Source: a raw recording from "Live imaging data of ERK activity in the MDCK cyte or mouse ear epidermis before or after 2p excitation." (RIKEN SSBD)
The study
The recordings use 2paRAF, an optogenetic RAF1 switch built on CRY2 fused to mTagBFP2, which absorbs two-photon light and passes the energy to CRY2. Light recruits RAF1 to the plasma membrane, upstream of ERK. ERK activity is read as the FRET/CFP ratio of a nuclear sensor in MDCK cysts, mouse organoids and living mouse ear epidermis, with or without phorbol ester (TPA).

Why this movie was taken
It is the activation scan itself, in the basal layer of the ear epidermis of a living mouse without TPA. Baseline and follow-up are separate recordings. Every frame delivers 810 nm light to the whole strip, from time 0, so there is no unstimulated period. One plane, 20 frames, 108 ms apart, 0 to 2.05 s; field 339 x 26 µm, enlarged 2x. Grey is the mean of two sensor channels (CFP and FRET, inferred; sensor probably EKAREV-nls), marking nuclei. It shows sensor brightness, not ERK activity or RAF1 position. About 27% of raw pixels saturate, so bright nuclei are flat white and brightness changes there are hidden.

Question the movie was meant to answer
The scan serves to deliver the stimulus; what can be asked of it is whether nuclear position, shape or unsaturated brightness changes during these two seconds.

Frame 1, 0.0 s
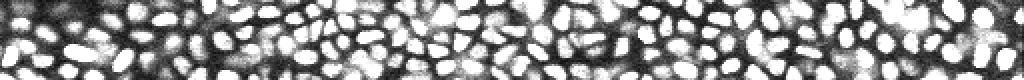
The basal keratinocytes of the ear epidermis sit on the basement membrane as a crowded proliferative sheet, renewing the layers above. Their oval nuclei are bright because the sensor, probably EKAREV-nls, is concentrated there, and the darker gaps between them are mostly cytoplasm and cell borders. Softer, dimmer nuclei probably lie slightly above or below this plane, as expected in an undulating epithelium.

In these cells, growth factor receptors normally activate RAS, which brings RAF1 to the plasma membrane. RAF1 then phosphorylates MEK, and MEK phosphorylates ERK, which can enter the nucleus and drive proliferation genes. 2paRAF bypasses the receptors: mTagBFP2 absorbs 810 nm light in pairs of photons and passes the energy to CRY2, whose activated form carries RAF1 to the membrane.

This first scan is already stimulating, so it is not a dark baseline. The nuclei are smooth-edged and closely spaced, with no obvious fragmentation or gaps from lost cells, so the sheet looks intact. Brightness differs between neighbours: in the close-up, one mottled, unsaturated nucleus lies beside flat white ones, probably reflecting sensor level and depth. RAF1 recruitment takes seconds and ERK activation minutes in other CRY2 systems, so nuclear shape and position will probably hold over these two seconds.

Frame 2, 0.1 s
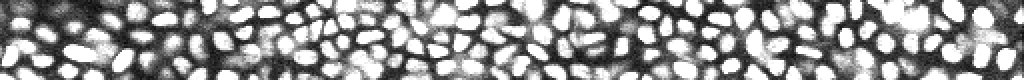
The basal sheet holds still over this tenth of a second. The same nuclei keep their outlines and spacing along the strip, and in the close-up the two large oval nuclei and their dimmer neighbours stay in place. The grain inside them and in the cytoplasm between them changes from scan to scan, as expected from photon noise at this speed, so it does not show chromatin or sensor moving. Neither heartbeat nor breathing visibly displaced the tissue in this interval.

Below what this sensor can show, the switch has probably begun to respond. Energy transfer from mTagBFP2 to CRY2 takes nanoseconds, but CRY2 must then change conformation and bind its membrane partner, and RAF1 must diffuse across the cytoplasm, which probably takes from a sizeable fraction of a second to several seconds. Steady nuclei therefore fit a pathway still at its first steps, but they cannot confirm that RAF1 has moved.

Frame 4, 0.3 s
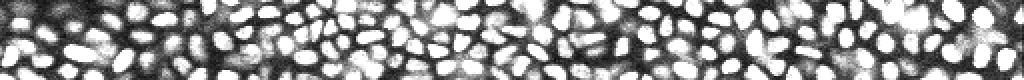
The basal sheet again shows no visible response to the light. Nuclei keep their places and outlines through 0.3 s, and in the close-up a saturated nucleus and the dimmer, softer one pressed against it, probably a neighbour at a slightly different depth, hold the same arrangement. At 0.3 s the sheet has shifted as one by only about 0.03 µm. A shift shared along the strip is probably passive movement of the ear with breathing or pulse, or slight vibration, rather than cells crawling. The speckles inside the dim nuclei come and go between scans, but their overall brightness shows no clear trend. Where saturation does not hide it, repeated 810 nm scanning has therefore not visibly bleached the sensor so far.

Stable brightness says little about ERK itself. When active ERK phosphorylates an EKAREV-type sensor, the sensor folds and passes more energy from CFP to its FRET acceptor, so one channel falls as the other rises, and averaging them partly cancels the change. ERK is also unlikely to have responded yet, because RAF1 must first gather at the membrane and then drive two successive phosphorylation steps, through MEK to ERK.

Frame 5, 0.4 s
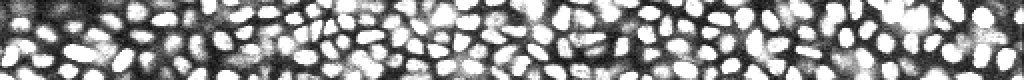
The basal keratinocytes keep their arrangement, and the slight sheet-wide shift of 0.3 s has reversed, as passive movement of the ear would. The close-up nuclei hold their edges to within a fraction of a micrometre, including the rounded, dimmer nucleus and the saturated one that meets its lower side. The dim nucleus looks more mottled than at 0.3 s, but its outline is unchanged and such grain has varied between earlier scans, so this is probably noise rather than chromatin rearranging or sensor leaving.

This stability fits how these cells are built. In stratified epithelia, keratin filaments linked through desmosomes and hemidesmosomes hold cells to their neighbours and the basement membrane, while the lamina stiffens each nucleus. Basal cells usually migrate over minutes to hours, far too slowly to register here. No nucleus visibly bursts or abruptly shrinks, so there is no sign of acute light damage. The early RAF1 steps may be advancing, but nothing here reports them.

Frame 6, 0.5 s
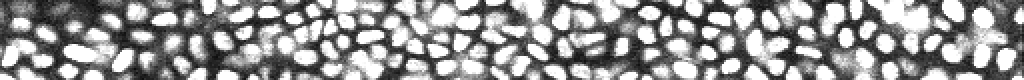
The basal keratinocytes still show no response at 0.5 s. In the close-up, the dim rounded nucleus, the saturated one below it and their neighbours keep their edges to within about a pixel. The darker patch inside the dim nucleus at 0.4 s has largely gone one scan later, while its outline and overall brightness hold. This strengthens the reading of that mottling as noise, since chromatin domains in other cells hold their positions far longer than a tenth of a second.

What is probably building up is the pool of activated CRY2. In other CRY2 systems the lit state takes minutes to revert in the dark, so each scan should add to the molecules switched by earlier ones, and repeated brief exposures act as one accumulating dose. RAF1 recruitment could therefore continue after scanning stops. Neither that dose nor RAF1's position can be read from these nuclei.

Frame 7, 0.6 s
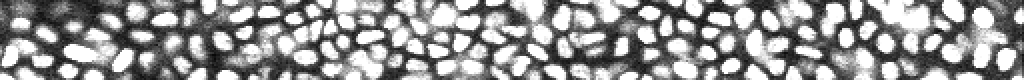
The basal keratinocytes still show no visible response at 0.6 s. In the close-up, the slanted oval nucleus, the wedge-shaped one below it and the dimmer one beside them keep their shapes and the dark cytoplasmic gaps between them. Their edges differ only slightly and not in a common direction, so this is noise at the nuclear margins rather than the sheet shifting or nuclei swelling. Faint grey patches inside the unsaturated nuclei change again without a clear overall dimming.

How little the tissue moves is informative. An anaesthetised mouse's heart usually beats four or five times in 0.6 s (above 450 beats per minute under isoflurane, PMC4858227), so vessels of the underlying dermis have probably pulsed repeatedly. The basal layer has nevertheless moved only by hundredths of a micrometre, chiefly in the brief shift at 0.3 s, although sampling near the heart rate could hide some motion. Activated CRY2 is probably still accumulating and RAF1 may be starting to gather at membranes, but a nuclear sensor cannot show either.

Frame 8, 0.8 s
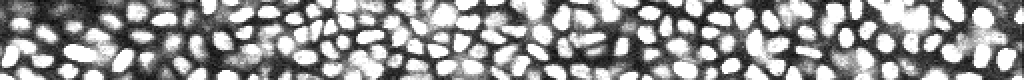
The basal keratinocytes still show no visible response at 0.8 s. In the close-up, the large oval nucleus keeps its outline, and the dim, patchy material beside it stays wedged between brighter nuclei. A bright speck there at 0.6 s fades one scan later and the patches rearrange, but with no sustained dimming or displacement, again as expected from noise. That dim region probably includes parts of nuclei above or below the focal plane, so its mottling is poor evidence for anything inside a single nucleus.

Depth also matters for the stimulus. Two-photon absorption falls steeply away from focus, so light should switch CRY2 mainly in this thin basal slice, largely sparing the layers above and the dermis below. Within each cell, activated molecules can diffuse out of that slice, so RAF1 could reach membrane beyond it. RAF1 has probably begun to bind, but this nuclear signal cannot show it.

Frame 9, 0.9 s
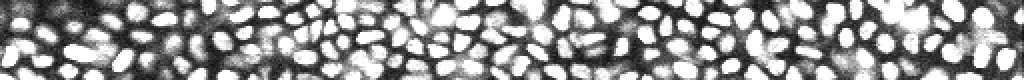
The basal keratinocytes still show no visible response at 0.9 s. In the close-up, the slanted oval nucleus, the rounder one above it and the mottled one beside them keep their outlines and the dark gaps between them. The whole sheet has again shifted together by about 0.03 µm, roughly 0.54 s after the shift at 0.3 s and in a similar direction. This suggests a repeating passive push, such as breathing, rather than a response to light. The round nucleus shows a few more grey specks near its lower edge, but this is no larger than the earlier flicker and too brief to count as sensor loss.

The sharp contrast between nuclei and cytoplasm does say something. A nuclear-targeted sensor stays concentrated only while the envelope is intact and import continues, so the scans have not visibly breached these nuclei. Ongoing import itself cannot be tested in so short a time.

Without TPA, which activates PKC and can feed into RAS and RAF1, these cells probably start from the ERK activity set by their own growth factors. Any RAF1 recruited by light would add to that, unseen here.

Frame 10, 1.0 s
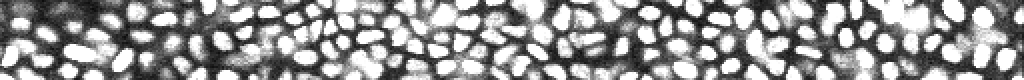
The basal keratinocytes still show no visible response at 1.0 s, about halfway through the scan, and the slight sheet-wide shift of 0.9 s has reversed. In the close-up, the tall oval nucleus, the mottled one beside it and their neighbours keep their outlines and the dark cytoplasmic gaps between them. The dim material beneath the oval nucleus, probably part of an out-of-focus cell, looks slightly brighter than one scan earlier, while grey specks in the mottled nucleus change place. Both changes are within the earlier flicker, so neither shows sensor entering or leaving a nucleus.

Reaching the membrane is also not the same as becoming active. In other cells, RAF1 must be released from its autoinhibited state, and usually paired with another RAF, before it phosphorylates MEK efficiently; bringing it to the membrane probably favours these steps by concentrating it. Some RAF1 may therefore be gathering there while ERK remains near its starting activity, but this signal reports neither.

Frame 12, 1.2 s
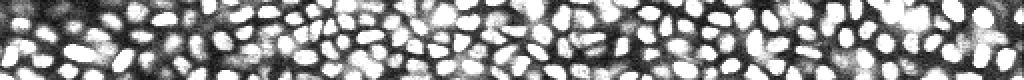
The basal keratinocytes still show no visible response at 1.2 s. In the close-up, the tilted oval nucleus and its three bright neighbours keep their outlines, and the dark gaps between them hold to within about a pixel. Grey flecks in the oval nucleus change from scan to scan but keep returning on the same flank, so that side is probably slightly dimmer, perhaps because it tilts out of focus or holds a nucleolus that excludes some sensor. This nucleus sits just at saturation, where a marked loss of sensor signal would show, and no sustained fall appears.

Location adds delay beyond RAF1 recruitment. In other cells, MEK is mostly cytoplasmic and must phosphorylate ERK on two residues while phosphatases remove those phosphates. Active ERK must then pass through nuclear pores to reach this sensor. Nuclear stillness after about a second is therefore expected, and says nothing about whether RAF1 has moved.

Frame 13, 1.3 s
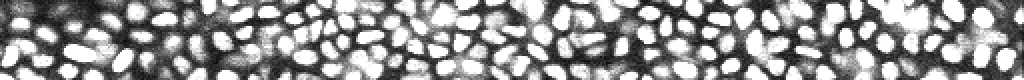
The basal keratinocytes still show no visible response at 1.3 s. In the close-up, the two bright nuclei, one above the other, and the mottled one beside them keep their outlines and the dark cytoplasmic gaps between them to within about a pixel. The dim material beneath the lower nucleus, probably part of a cell mostly out of focus, keeps its extent and overall brightness while its grain rearranges, so unsaturated signal again shows no clear loss.

Any effect on neighbouring cells should come later still. In mouse epidermis and MDCK sheets, active ERK can spread from cell to cell when a cell sheds EGF-family ligands that activate EGFR next door, but such waves take minutes. Cells outside this strip could later receive that signal without having been lit, if the light-driven ERK response is strong enough to trigger shedding. Here RAF1 is probably still gathering at membranes, unseen by this nuclear sensor.

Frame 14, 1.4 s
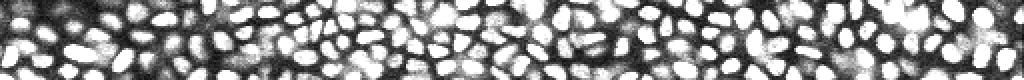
The basal keratinocytes still show no visible response at 1.4 s. In the close-up, the broad nucleus at the top and the rounded one lower down keep their outlines and the dark cytoplasmic gaps around them. The sheet has shifted together by about 0.03 µm for a third time, again about 0.54 s after the last. Such regularity points to a rhythmic source outside the epidermis rather than to cells responding. Between the two nuclei, a small, unsaturated one gains a few grey flecks while the hazy material beneath it loses a bright streak and brightens elsewhere, a reshuffling no larger than earlier flicker. That haze is probably another nucleus out of focus. A dividing cell, whose sensor spreads once the envelope breaks down, could also look diffuse, but one plane cannot settle this.

The light dose may be similar along the strip, but the response need not be. Cells probably differ in how much 2paRAF they carry, and in other cells active ERK phosphorylates RAF1 and dampens it. Such differences would emerge over minutes, and sensor brightness here cannot predict them.

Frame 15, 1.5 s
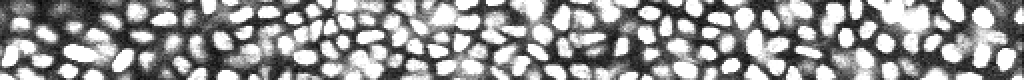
The basal keratinocytes still show no visible response at 1.5 s. In the close-up, the saturated nuclei and the small, nearly saturated one between them keep their outlines and the dark cytoplasmic gaps to within about a pixel. The hazy, unsaturated nucleus pressed against the lower one keeps its extent while its bright specks rearrange. The dim material beside it looks slightly brighter, but one scan's difference within the earlier flicker is not evidence of sensor arriving.

Lit CRY2 may also do more than carry RAF1 to the membrane. In other cells, activated CRY2 binds other CRY2 molecules, and such clustering can bring RAF1 molecules together and favour the pairing they need for activity. Whether 2paRAF clusters in these keratinocytes is unknown, and clusters usually take seconds or longer to become visible. The specks here cannot be read as clusters, because they do not persist and this signal is the nuclear sensor, not the switch.

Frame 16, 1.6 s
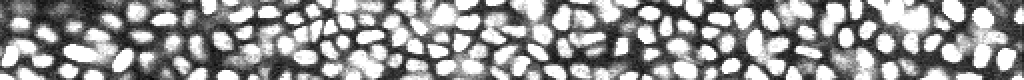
The basal keratinocytes still show no visible response at 1.6 s. In the close-up, the broad nucleus at the bottom and the three along the top keep their places and the dark cytoplasmic gaps between them to within about a pixel. The nucleus on the right looks slightly narrower at its lower end, but its neighbours do not move with it, so noise at a dim edge explains this better than shrinkage or tissue drift. The broad nucleus gains a few faint grey flecks, too slight and brief to count as bleaching or sensor loss.

For the tissue, what matters is probably how long and how strongly ERK is later active. In mouse epidermis, bursts of ERK activity have been linked to passage from G2 into mitosis, over minutes to hours. A scan of seconds can therefore only start such a response. RAF1 recruitment may be under way, but these nuclei neither confirm nor exclude it.

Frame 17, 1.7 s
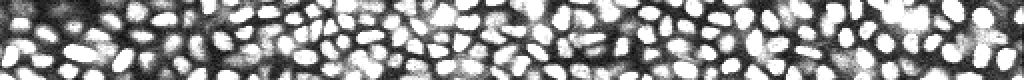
The basal keratinocytes still show no visible response at 1.7 s. In the close-up, the tilted nucleus, the rounder one beside it and the oval one below keep their outlines and the dark gaps between them to within about a pixel. Faint grey flecks in the tilted nucleus shift toward its middle, and the haze beside the oval one changes grain without clearly dimming, all within the earlier flicker.

Those gaps are where RAF1 would be moving, since each holds the cytoplasm and facing membranes of two neighbouring cells. mTagBFP2 on the switch might leak weakly into the CFP channel, in which case strong recruitment could brighten the cell borders. No steady bright rim appears, but this is not evidence against recruitment: any leak is unknown and probably small, the gaps are only a few pixels wide, and their grain is noisy. RAF1 may be gathering there unseen.

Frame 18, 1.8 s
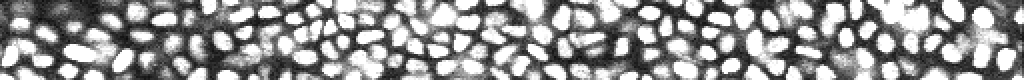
The basal keratinocytes still show no visible response at 1.8 s. In the close-up, the small mottled nucleus, the saturated one beside it and the two larger ones below keep their positions and dark cytoplasmic gaps to within about a pixel. The left of the lower pair looks greyer along its right flank, while bright specks rearrange in the small nucleus. Neither change exceeds the earlier flicker.

The sensor's mobility also argues against reading that flank as local loss. If, like other soluble nuclear proteins of its size, it crosses a nucleus in roughly a second, a depleted patch would soon refill from the rest. A lasting dim side would therefore more likely reflect nuclear tilt, depth or a nucleolus. The same mixing means the FRET ratio normally reports ERK activity averaged over the nucleus. RAF1 recruitment at the cell edge remains unseen.

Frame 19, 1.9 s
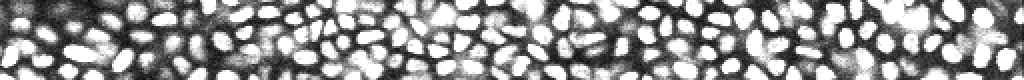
The basal keratinocytes still show no visible response to light at 1.9 s. In the close-up, the upright oval nucleus, the tilted one beside it and the larger one below keep their outlines and the dark cytoplasmic gaps between them. A few faint grey flecks in the larger nucleus and rearranged specks in the hazy one beside it, probably out of focus, are within the earlier flicker. The sheet makes its fourth 0.03 µm shift, so the rhythm of about 0.54 s has held since 0.3 s. This is close to breathing under isoflurane (97 ± 5 breaths per minute soon after induction, PMC4858227), the likeliest source if this mouse was similarly anaesthetised. A faster heartbeat sampled too slowly, or vibration, is not excluded.

With the scan nearly over, how long the signal lasts will probably depend on how it is switched off. In another CRY2 system, cargo joined the membrane within 10 s of light and left over about 5 min in the dark (PMC5309899), while phosphatases remove the phosphates from MEK and ERK. Any ERK response should therefore outlast the light and then fade, but without TPA it could be weak. Only the follow-up FRET/CFP recording could show this.

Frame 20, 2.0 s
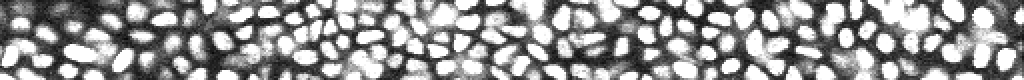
The basal keratinocytes end the scan as they began it, with no visible response at 2.0 s. Toward one end of the strip, the large elongated nucleus and its saturated neighbours keep their outlines and dark cytoplasmic gaps, and the sheet-wide shift of 1.9 s has reversed. The smaller, unsaturated nucleus above loses a bright band, but this is within the earlier flicker and does not show sensor loss.

Over two seconds of stimulation, the nuclei therefore did not rearrange or change shape detectably; their only coherent motion was the rhythmic 0.03 µm shift of the whole sheet, with perhaps a comparably small slow drift. Unsaturated signal fell by no more than about 1%, so bleaching was slight at most. The sheet tolerated the light without visible acute damage, which should help in matching the same cells between the baseline and follow-up recordings.

Lit CRY2 is probably still carrying RAF1 to the membrane, unseen. Whether ERK then rises is open: without TPA, basal RAS activity, phosphatases and 2paRAF level could keep the response weak.

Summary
Basal keratinocytes form the proliferative layer of the ear epidermis. Growth factor receptors normally act through RAS to bring RAF1 to the plasma membrane, where it starts the RAF1-MEK-ERK cascade. Here 2paRAF bypasses the receptors: mTagBFP2 absorbs 810 nm light in pairs of photons and passes the energy to CRY2, which carries RAF1 to the membrane. Activated CRY2 probably accumulated with each scan from 0 s.

The sensor, concentrated in nuclei, shows no visible response to this stimulus. From 0 to 2.05 s the nuclei kept their outlines, neighbours and intervening cytoplasmic gaps. The whole sheet shifted together by about 0.03 µm at 0.3, 0.9, 1.4 and 1.9 s and returned each time, a rhythm of about 0.54 s that probably comes from breathing or pulse rather than from light. Grain in unsaturated nuclei was unrelated from scan to scan and grew with brightness as photon noise does. No nucleus visibly burst, shrank or lost its contrast with the cytoplasm. This fits other CRY2 systems, where membrane recruitment takes up to about 10 s (PMC5309899) and RAF-driven ERK phosphorylation was measured after minutes of light (PMC4812324), but neither RAF1 recruitment nor ERK activity can be read here.

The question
The movie answers this partly. Nuclear position and shape show no change attributable to light. Comparing the first and last half-second, no tracked nucleus moved by more than about 0.12 µm, and the areas of clearly bright nuclei changed by less than 5%, averaging near zero. The only clear coherent motion was the reversible 0.03 µm rhythm; movement in depth could be missed. Unsaturated brightness fell by about 0.5% over two seconds, barely above its scatter, so bleaching was slight at most and there was no gain; saturated nuclei could hide a real change. With every scan stimulating and no unlit control, even a change could not have been assigned to 2paRAF. Stillness neither supports nor excludes RAF1 recruitment or later ERK activation, which needs the separate FRET/CFP recordings.

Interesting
1. Nuclei look smaller and more crowded in a zone between about a quarter and three-eighths of the way along the strip: median in-plane area about 20 µm² against 25 µm² elsewhere, with roughly 21-26 nuclei per 42 µm of strip against 14-21. This could reflect local crowding or recent divisions, or the plane cutting nuclei at different heights. The crowding is fairly clear, the size difference less so because apparent area depends on brightness, and the cause is uncertain. A z-stack with a membrane marker and EdU labelling would separate these.

2. Hazy, dim nuclei lie among sharp, bright ones throughout. Most are probably out of focus in an undulating sheet, but some could be low-expressing, dividing or leaving the basal layer. I am moderately sure of depth, unsure of the rest. Z-stacks, a chromatin marker and keratin 10 staining would test this.

3. The sheet pulses by about 0.03 µm every 0.54 s, near 110 per minute. That is close to the breathing rate under isoflurane (97 ± 5 per minute soon after induction, PMC4858227), and so small that the mounting or the skin's attachments probably damp it strongly. I am confident of the rhythm but only moderately of its source, because a heartbeat near 440 per minute sampled every 108 ms could produce the same period, as could vibration. Faster line scans with breathing and electrocardiogram traces would test this.

